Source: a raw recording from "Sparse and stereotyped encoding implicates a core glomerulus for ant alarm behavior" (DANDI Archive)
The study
The authors image odour-evoked calcium signals in the antennal lobe, the brain's first smell centre, of living clonal raider ants (Ooceraea biroi). They ask how alarm pheromones are represented across its glomeruli and how alike this is between individuals. Other recordings use other alarm pheromones, general odorants or paraffin oil (negative control).

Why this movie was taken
It is one recording of many in that collection, not chosen for what it shows. A worker, 97-104 days into adulthood, received 48% 6-methyl-5-hepten-2-one, an ant alarm pheromone, from 2.3 to 7.3 s. GCaMP6s in olfactory sensory neuron axons brightens as calcium rises. The right antennal lobe is filmed; up is lateral and right anterior, though the picture may be rotated or mirrored. Left: fluorescence, dim planes brightened. Right: rise over the first two volumes, black (0% or less) to white (+204%); falls are not shown, and movement or depth drift can cause speckle, patches or bright edges. Both are maximum projections of 8 of 33 planes, 15 µm apart (35-140 µm deep), so depth is lost. Sideways shifts were corrected; bleaching was not. 40 volumes, about 1.2 s apart, 0 to 47.18 s; 0.385 µm per pixel. No glomerulus is labelled.

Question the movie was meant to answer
Does calcium in the sensory axons change around this odour, and if so where, when and for how long?

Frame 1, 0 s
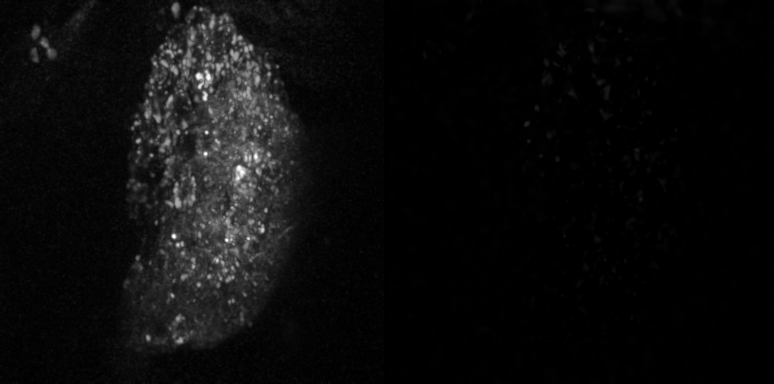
The antennal lobe here is where smell enters the ant's brain. Each olfactory sensory neuron in the antenna sends its axon to this lobe, where axons of neurons sharing a receptor type generally converge on one glomerulus, synapsing with projection neurons and local interneurons; other work counts roughly 500 glomeruli in this species. An odorant that opens the receptor channels makes the neuron fire, and spikes reaching its terminals admit calcium through voltage-gated channels, which drives transmitter release. GCaMP6s reports that calcium, so it shows the input to the lobe rather than the interneurons' or projection neurons' output. The experiment will ask which glomeruli the alarm pheromone recruits, and for how long.

No odour has arrived yet, and the axons are at rest. Their resting GCaMP6s fills an elongated lobe with densely packed spots and fine neuropil, probably axon terminals and swellings within closely packed glomeruli. The brightest spots could hold more sensor, more axons or higher resting calcium; brightness alone does not mean firing. The rise map is almost empty, as it must be when this volume helps set the baseline; its scattered faint specks fit noise, slight movement or spontaneous activity, and one volume cannot separate these.

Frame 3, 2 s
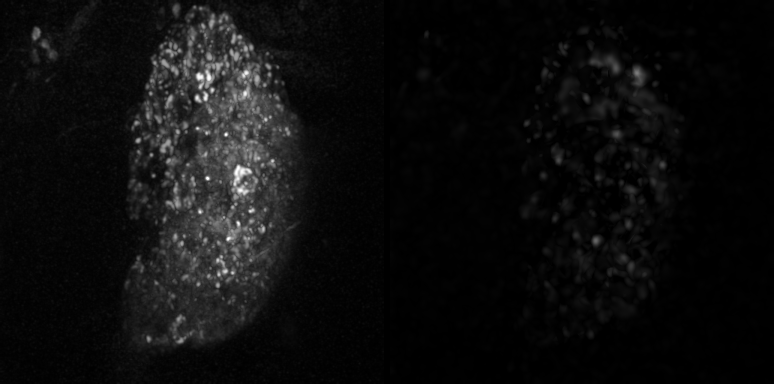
The lobe has just shifted or deformed, and its axons have had almost no time to respond. This volume falls right at odour onset, about 2.4 s against valve opening at 2.3 s. The pheromone may barely have reached the antenna, and GCaMP6s takes a few hundred milliseconds to brighten, so tissue movement is the likelier source of what changes here.

Weak rises now speckle the whole lobe. A pair of elongated bright bodies on one flank has lost its shape, the small cluster outside the lobe has changed too, and the brightest mid-lobe cluster now shows as a ring, as if the brain moved in depth and was cut through at a new level. An ant's own movement at odour arrival could do this, though the movie cannot show that.

Two broader patches near the nominally lateral end stand out, the more compact one already about 50% up. Their rounded form would fit axon terminals in a few glomeruli, but patches that arrive with a shift count as odour input only if they grow and persist apart from it.

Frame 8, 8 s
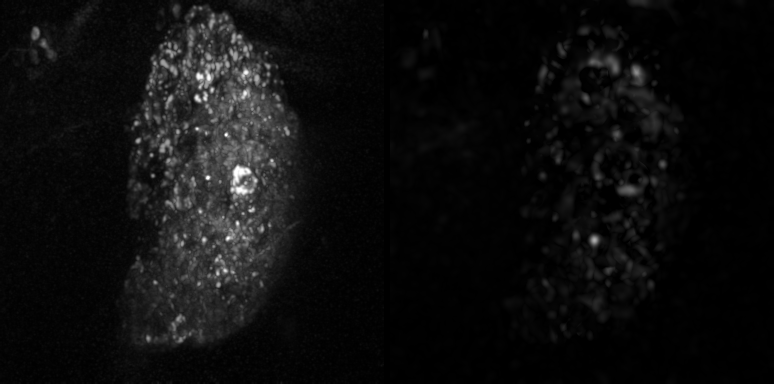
One set of sensory axons is probably taking in calcium, those forming the bright mid-lobe ring. The lobe has been nearly still since about 2.4 s, with its resting anatomy keeping the same pattern, yet the ring brightens late in the pulse: along its strongest edge the rise grows from about 26% at 5 s to 45% at 7 s and 58% at 8.5 s. Nothing else in the raw view changes as much over those volumes. A rise confined to one structure, beginning a few seconds after the valve opened, fits odour-driven firing that admits calcium into terminals of one glomerulus better than movement of the whole lobe, though a small local displacement is not excluded. The pheromone also needs time to travel to the antenna.

The two broad patches near the nominally lateral end behave differently. They appeared with the shift at odour onset, reached full strength by about 4-5 s and stayed flat or weakened slightly by 8.5 s. They and the dark hollow beside one of them could therefore be displaced tissue; a response that happened to begin with the shift remains possible. A small spot farther down the lobe also brightened gradually.

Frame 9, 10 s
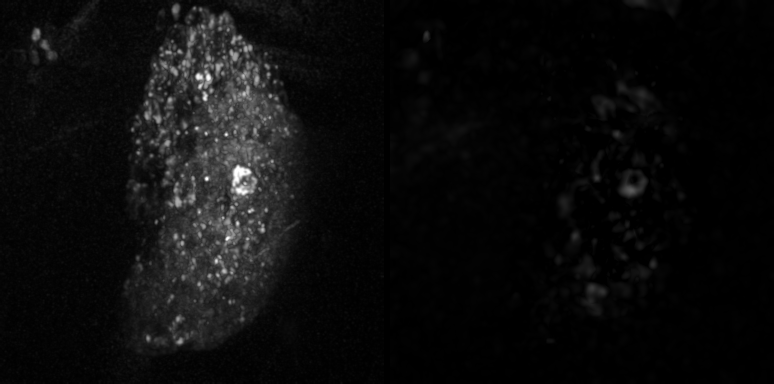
The lobe has moved back close to its depth before the odour, which gives a direct comparison between resting and stimulated axons. The paired bright profiles on one flank, lost since 2.4 s, return, and the neuropil again looks much as it did at 1.2 s. At this depth both patches near the nominally lateral end vanish, along with the small spot farther down and most of the speckle. They therefore belonged largely to the displaced position, because calcium clearance could dim terminals but would not restore earlier anatomy.

The mid-lobe ring keeps its rise, now around its whole circumference and about 55% along its brightest edge. Comparing the raw view with 1.2 s, the ring is the one structure that has clearly brightened. Calcium in axon terminals is now the better explanation, about 2.4 s after the valve closed; lingering odour, continued firing and slow GCaMP6s decay could all sustain it. The bright circumference may mean that the sensory axons crowd around a glomerulus's rim, as reported in some Hymenoptera, though depth movement can also shape it. The flank beside the returned profiles shows no rise yet.

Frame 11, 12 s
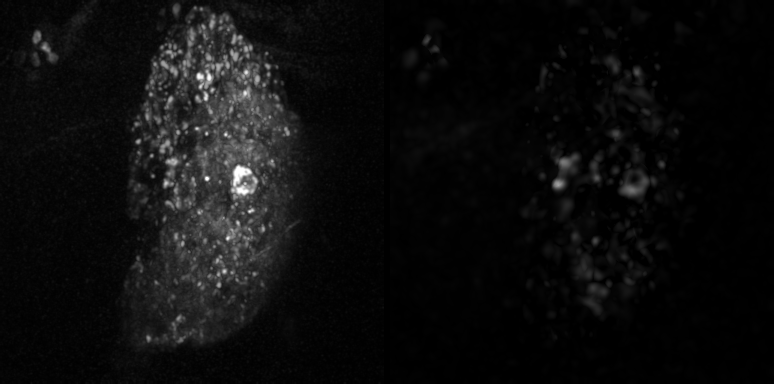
A second set of axons is probably filling with calcium. A pair of joined, rounded bodies on one flank appears at 11 s and strengthens by 12 s, the lower one going from no rise at 10 s to about 33% and then 69%. The lobe did move between 10 and 11 s: weak speckle returns, the flank's elongated profiles break up beside the bodies, and the cluster outside the lobe changes. But it moved back toward the depth it held during the pulse, where this same site showed no rise, so a return to that depth does not by itself explain the brightening. Calcium entry does, starting about 3 s after the valve closed. In another trial of this ant with this pheromone the same pair brightens too, there within about 7 s of the start, so the response seems repeatable but its delay is not. Slow clearing of a concentrated odour or late recruitment of these axons could cause the lag, and spontaneous firing is not excluded.

The mid-lobe ring keeps growing through the rearrangement, to about 66% along its brightest edge, as continued calcium in its terminals would make it. A faint arc beside it at 11 s has broken into spots by 12 s and says little.

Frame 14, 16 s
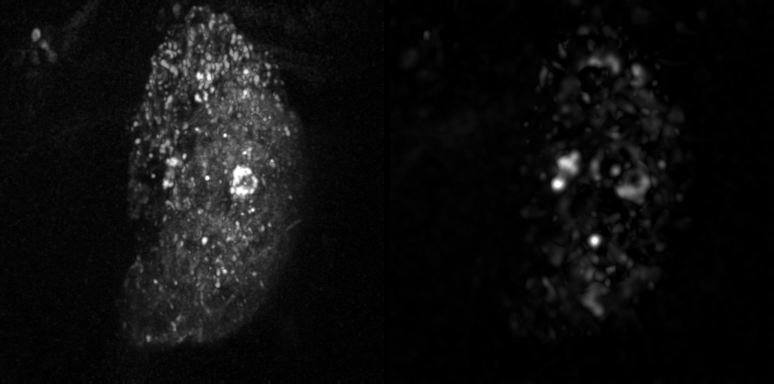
The flank axons keep loading with calcium almost 9 s after the pheromone ended. The joined bodies brighten with their shapes kept, the lower one reaching about 139% by 14.5 s and then levelling off, the upper one still climbing. The resting anatomy around them changes little over these volumes, and since 8.5 s these bodies have brightened far more than anything else in the raw view. Brief calcium entry followed by clearance and GCaMP6s decay would be dimming by now, so the axons are probably still firing, through lingering odour or activity that outlasts it. Prolonged responses that outlast the odour are known in fly sensory axons (PMC5960692).

The mid-lobe ring also strengthens, to about 85% along its brightest edge.

Slow creep in depth probably explains other changes. Arcs around dark hollows, near the nominally lateral end and beside the ring, fit displaced tissue, as does the continued fading of the cluster outside the lobe. A small spot farther down grows steadily and stands out in the raw view too. It is compact enough to be active terminals, but it vanished with the shift at 10 s, which makes displacement likelier.

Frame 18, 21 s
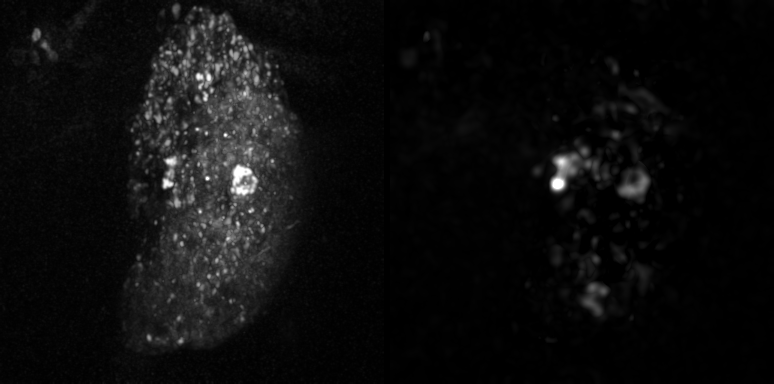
The lobe shifts again in two steps, at about 18 and 21 s, while the calcium signal in the flank axons continues through both. The small spot farther down dims at 18 s, holds at 19 s and is gone by 21 s from both the rise map and the raw view. The arcs near the nominally lateral end weaken at 18 s and are almost gone by 21 s, along with most of the speckle. Smooth calcium clearance would not pause and then erase so many structures together, so these fit displaced tissue.

By 21 s the lobe has again come close to the depth it held at 10 s, when the flank bodies showed no rise. The lower body is now at its strongest, about 178%, almost 14 s after the valve closed. Calcium raised in its axons during the intervening 11 s explains that difference far better than depth does. Its upper partner dims and spreads into neighbouring spots, so its outline does depend on depth.

The mid-lobe ring holds its average rise and becomes more even around its rim.

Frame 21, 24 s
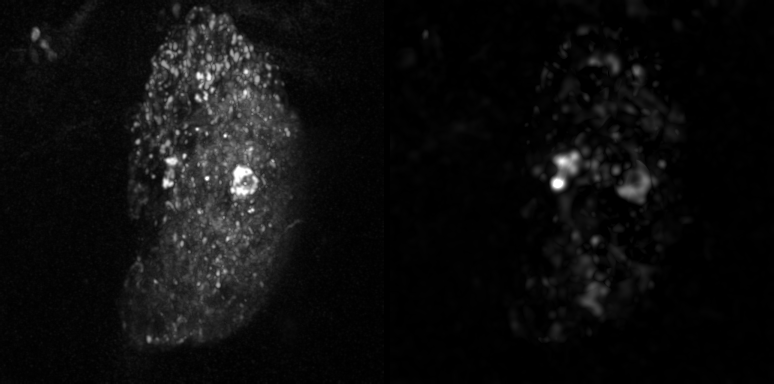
The lobe has probably shifted back toward an earlier depth and then nearly held still, so the weak rises that return across it about 15-17 s after the valve closed are poor evidence of renewed odour input. They come back together at 22 s, strengthen slightly by 23 s and then hardly change. The arcs near the nominally lateral end reappear around a dark hollow, and a small spot reappears farther down. At the same step, raw axon profiles just below the flank bodies fade. Sensory axons of many receptor types could fire together, but that would not erase resting anatomy next door.

The lower flank body stays near its peak through this change of depth, and its upper partner resolves into several joined lobes, probably neighbouring axon swellings. The mid-lobe ring loses its evenness and is again strongest along one edge. Both still hold their calcium signal without the steady dimming expected after a brief pulse, so their axons probably keep firing, or clear calcium unusually slowly. The movie cannot separate these.

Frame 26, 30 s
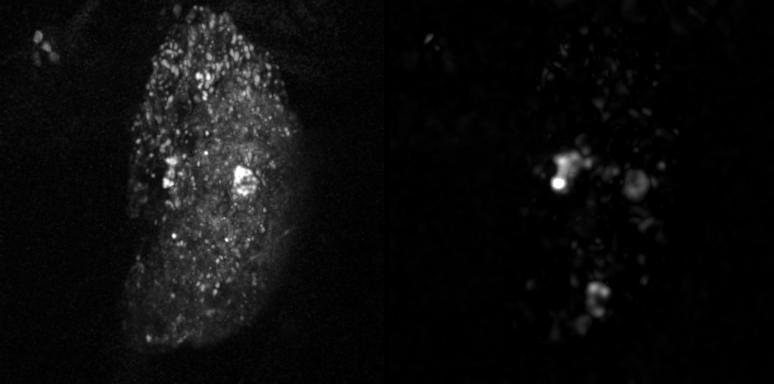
The lobe keeps changing depth, so most of these widespread rises are not odour input, but the flank axons hold their calcium signal throughout. The arcs and speckle strengthen and weaken together between neighbouring volumes up to 29 s, then nearly all vanish in one step by 30 s. GCaMP6s decay would not alternate like this. In the raw view some bright mid-lobe spots vanish while others appear, so the sampled planes have reached a level not seen in the preceding volumes.

The mid-lobe ring becomes even again at that step, and its rise drops by about a third, from roughly 55% to 38% on average. Such a sudden fall probably reflects the new depth more than calcium clearance. A curved cluster farther down the lobe sharpens from a diffuse patch in the same step, so at least part of its brightening is also displacement.

The lower flank body dips at 27 s, when the lobe shifts, and recovers at once. It is still near 175% about 23 s after the valve closed, while its upper partner spreads into neighbouring spots. Depth therefore modulates what is seen of the pair, on top of a lasting rise in its axons.

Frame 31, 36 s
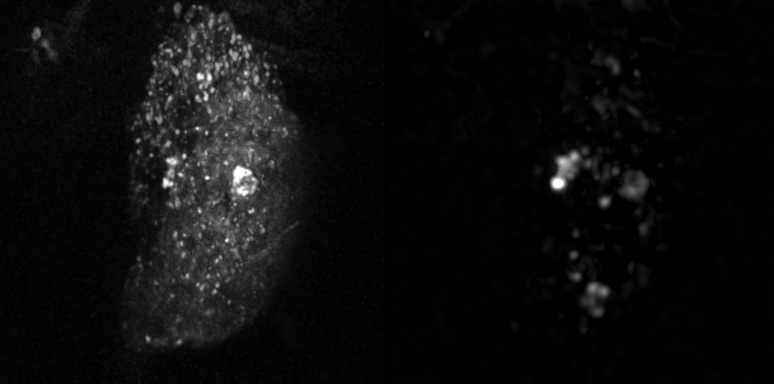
The lobe keeps rocking in depth, so few of the new changes can be credited to axons, now almost 29 s after the valve closed. A bright mid-lobe spot in the raw view vanishes at 31 s, returns at 33 s and is gone again from 34 s, while a thin process along the opposite flank fades and reappears out of step with it. The cluster outside the lobe flares only at 33 s, and the upper flank body briefly becomes an arch at 34 s. Such reversals are too abrupt for calcium clearance and GCaMP6s decay.

A compact spot between the flank bodies and the mid-lobe ring, slightly farther down, emerges at 34 s and strengthens by 36 s. Calcium could be entering a few axon terminals there, but its start coincides with the depth change.

The lower flank body stays at about 160-170% throughout, as sustained calcium in its axons would keep it. The ring persists at the lower level it reached at 30 s. The curved cluster outlasts several reversals, and its rounded parts stay distinct. A slow calcium rise could contribute to it, but it is weaker than the flank signal and harder to separate from displacement.

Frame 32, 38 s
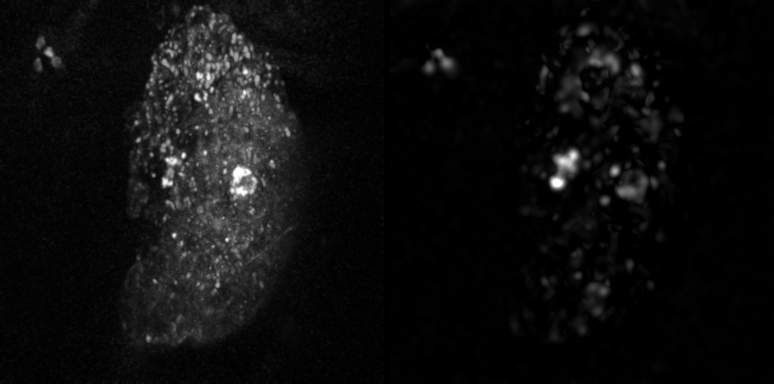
The lobe has probably rocked back toward a depth it held a few volumes before 30 s, so this widespread rise, about 30 s after the pheromone ended, is unlikely to be a late sensory volley. Patches curve around the dark hollow near the nominally lateral end again, speckle returns across the lobe, and the mid-lobe ring is once more strongest along one edge. The cluster outside the lobe flares too, and in the raw view it resolves into several rounded profiles. Axons firing together could raise calcium in many terminals, but would not redraw structures inside and outside the lobe in one step.

The curved cluster dims as the rest brightens, so displacement clearly shapes its signal. A compact spot appears beside the ring, but only with this shift.

The lower flank body dims only slightly, while its upper partner brightens and draws together. A signal this steady through another large change of depth is best read as calcium still raised in these axons, though its persistence alone would not tie it to the odour.

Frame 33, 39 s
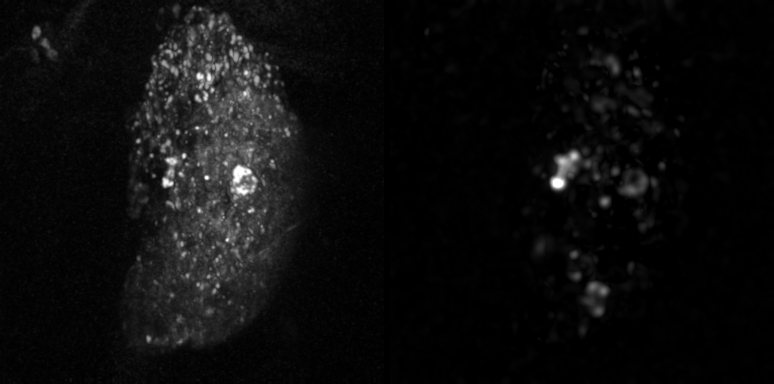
The lobe has probably rocked back within a single volume, undoing most of the widespread rise seen at 38 s, which therefore was not a lasting calcium signal in the sensory axons. The patches around the dark hollow near the nominally lateral end mostly collapse, and the cluster outside the lobe loses its rise as its profiles rearrange in the raw view. The curved cluster does the reverse, brightening and separating into rounded parts again. Calcium clearance and GCaMP6s decay over about 1.2 s could dim some terminals, but would not brighten others or redraw resting structures in step.

The compact spot that appeared beside the mid-lobe ring fades, supporting displacement as its cause, whereas another between the ring and the flank bodies, slightly farther down, holds. The ring dims but stays strongest along one edge. The lower flank body is undiminished at about 167%, some 31 s after the valve closed, so calcium in its axons is probably still raised.

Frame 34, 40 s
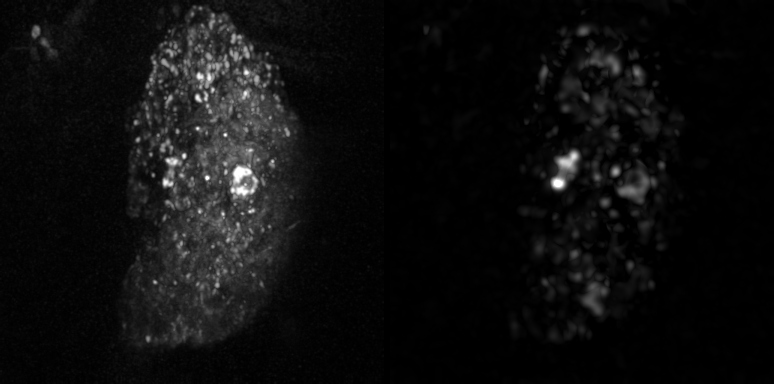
The lobe has probably rocked back again within one volume, so this broad rise, almost 33 s after the valve closed, is not convincing late odour input. Weak patches return around the dark hollow near the nominally lateral end, and speckle spreads across the lobe to its far end. The compact spot beside the mid-lobe ring brightens again as the spot slightly farther down dims, and the curved cluster loses its separate rounded parts. Many axons could fire together, but shared displacement better explains these opposite changes.

The cluster outside the lobe rearranges in the raw view without flaring as it did at 38 s. The tissue therefore probably deforms or stops at varying depths.

The ring strengthens along one edge with this shift, as it has at similar steps before. Both flank bodies largely keep their shape and brightness, the lower one at about 150%. One volume cannot tell whether its slight dimming is the start of calcium clearance or an effect of the movement.

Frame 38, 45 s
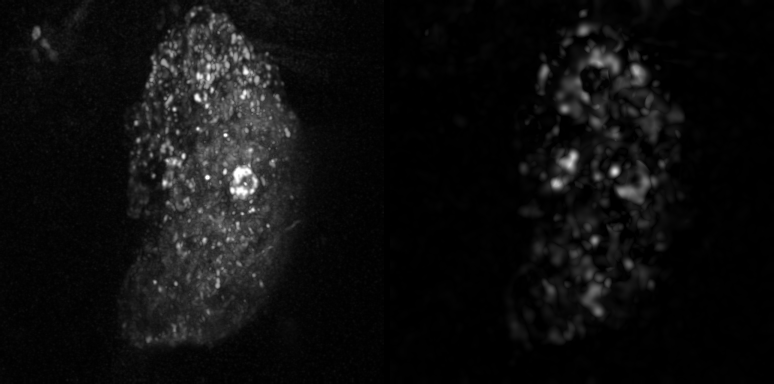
Calcium is probably now clearing from the flank axons. The lower flank body, bright since about 13 s, dims progressively from about 145% at 41 s to 90% at 45 s, and its upper partner fades more mildly. The resting anatomy changes less between these volumes than at almost any earlier time, and the lower body keeps its place as it dims. A decline over several seconds in a nearly still lobe fits falling calcium and GCaMP6s decay as firing ends. In another trial of this ant with this pheromone, the pair likewise fades from about half a minute after the start. Slow drift may still add to the loss.

That drift shows elsewhere. The compact spot beside the mid-lobe ring strengthens slightly, the patches around the dark hollow near the nominally lateral end build up, and a small spot farther down appears by 42 s and stays, while the spot just below the ring stays faint. Late calcium entry into a few axons remains possible, but these structures have come and gone with movement before. The ring holds its rise along one edge, so its time course differs from the flank's.

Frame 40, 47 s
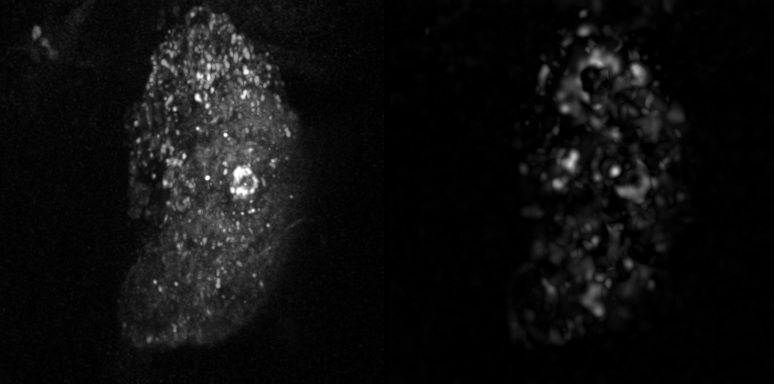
The flank axons are still losing their calcium signal as the recording ends, about 40 s after the valve closed. The lower flank body is down to about 71%, less than half its peak, in a lobe that has nearly stopped moving. A small spot farther down dims a little, and the thin process on the opposite flank fades in the raw view, so slow depth drift probably continues. The patches around the dark hollow and the compact spot beside the mid-lobe ring hold; both have followed movement before, so displaced tissue explains them better than calcium. The ring's bright edge holds as well.

Over the whole movie, two sets of axons rise after the pheromone in a way that movement alone explains poorly. The ring brightens from about 6 s and never clearly recovers. The flank pair brightens from 11 s, peaks near 21 s and declines from about 40 s. Both outlast the 5 s pulse by far, and spontaneous activity is not excluded without an odourless control. The patches near the nominally lateral end, present during the pulse and gone by 10 s, followed the tissue instead. Other weak responses could be hidden by motion or lie between the sampled planes.

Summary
Each olfactory sensory neuron sends its axon from the antenna to a glomerulus in this lobe. Odour-driven spikes admit calcium into its terminals, triggering transmitter release, and GCaMP6s reports that input. At 0 s the axons show their resting pattern of closely packed spots and fine neuropil. At 2.4 s, too early for a clear response, the lobe shifts or deforms and two patches appear near the nominally lateral end; they are gone by 10 s, when the lobe returns close to its starting depth. Two structures behave differently. A mid-lobe ring brightens from about 6 s in a nearly still lobe and keeps its rise at 10 s, back near the resting depth. From 11 s a pair of joined bodies on one flank brightens; the lower one peaks at about 178% near 21 s, stays bright until about 39 s, then falls to about 71% by 47 s. Elsewhere, rises come and go together as the lobe rocks in depth, finishing with slow drift.

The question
Yes, probably, in at least two small places, though movement obscures much of the lobe. In the ring the rise begins about 4 s after the valve opened, while the odour is on, and lasts to the end, its level shifting with depth. In the flank pair it begins between 10 and 11 s, about 3 s after the valve closed, and lasts more than 35 s, declining from about 40 s. Volumes taken at closely similar depths differ mainly at these two sites, so displacement alone explains them poorly. In another trial of the same ant with the same pheromone the flank pair again rises and then fades over about a minute, though it starts several seconds sooner; with 4-methyl-3-hexanol it hardly rises from a brighter start. The ring's rise is less clearly repeated. No odourless control was compared, so spontaneous activity is not excluded. The early lateral patches and the broad pattern at 47 s are probably displaced tissue. A small response could be hidden by motion or lie between planes.

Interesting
1. The mid-lobe profiles form a lasting ring around a darker centre (2.4-47 s) and brighten as a ring. Sensory axons may concentrate at one glomerulus's rim, as in other Hymenoptera. I am moderately unsure, since depth movement also shapes the ring. Finely spaced imaging with a synaptic or neuropil stain would test it.

2. The flank axons respond late and stay raised for over half a minute after a 5 s pulse. Concentrated odour may linger at the antenna, or these neurons may keep firing, as prolonged responses in fly sensory axons show is possible (PMC5960692). My confidence that this is calcium is fairly high, and that the odour causes it moderate, because the delay differs between trials. Repeating the pulse at lower concentrations and with paraffin oil, while monitoring odour at the antenna, would separate these.

3. The lobe moves near odour onset and again later. The ant could be reacting to the alarm pheromone, or moving spontaneously; the 1.2 s volumes cannot order movement and odour arrival. My confidence in a reaction is low. Filming antennae and legs while comparing pheromone with paraffin oil over repeated trials would test it.

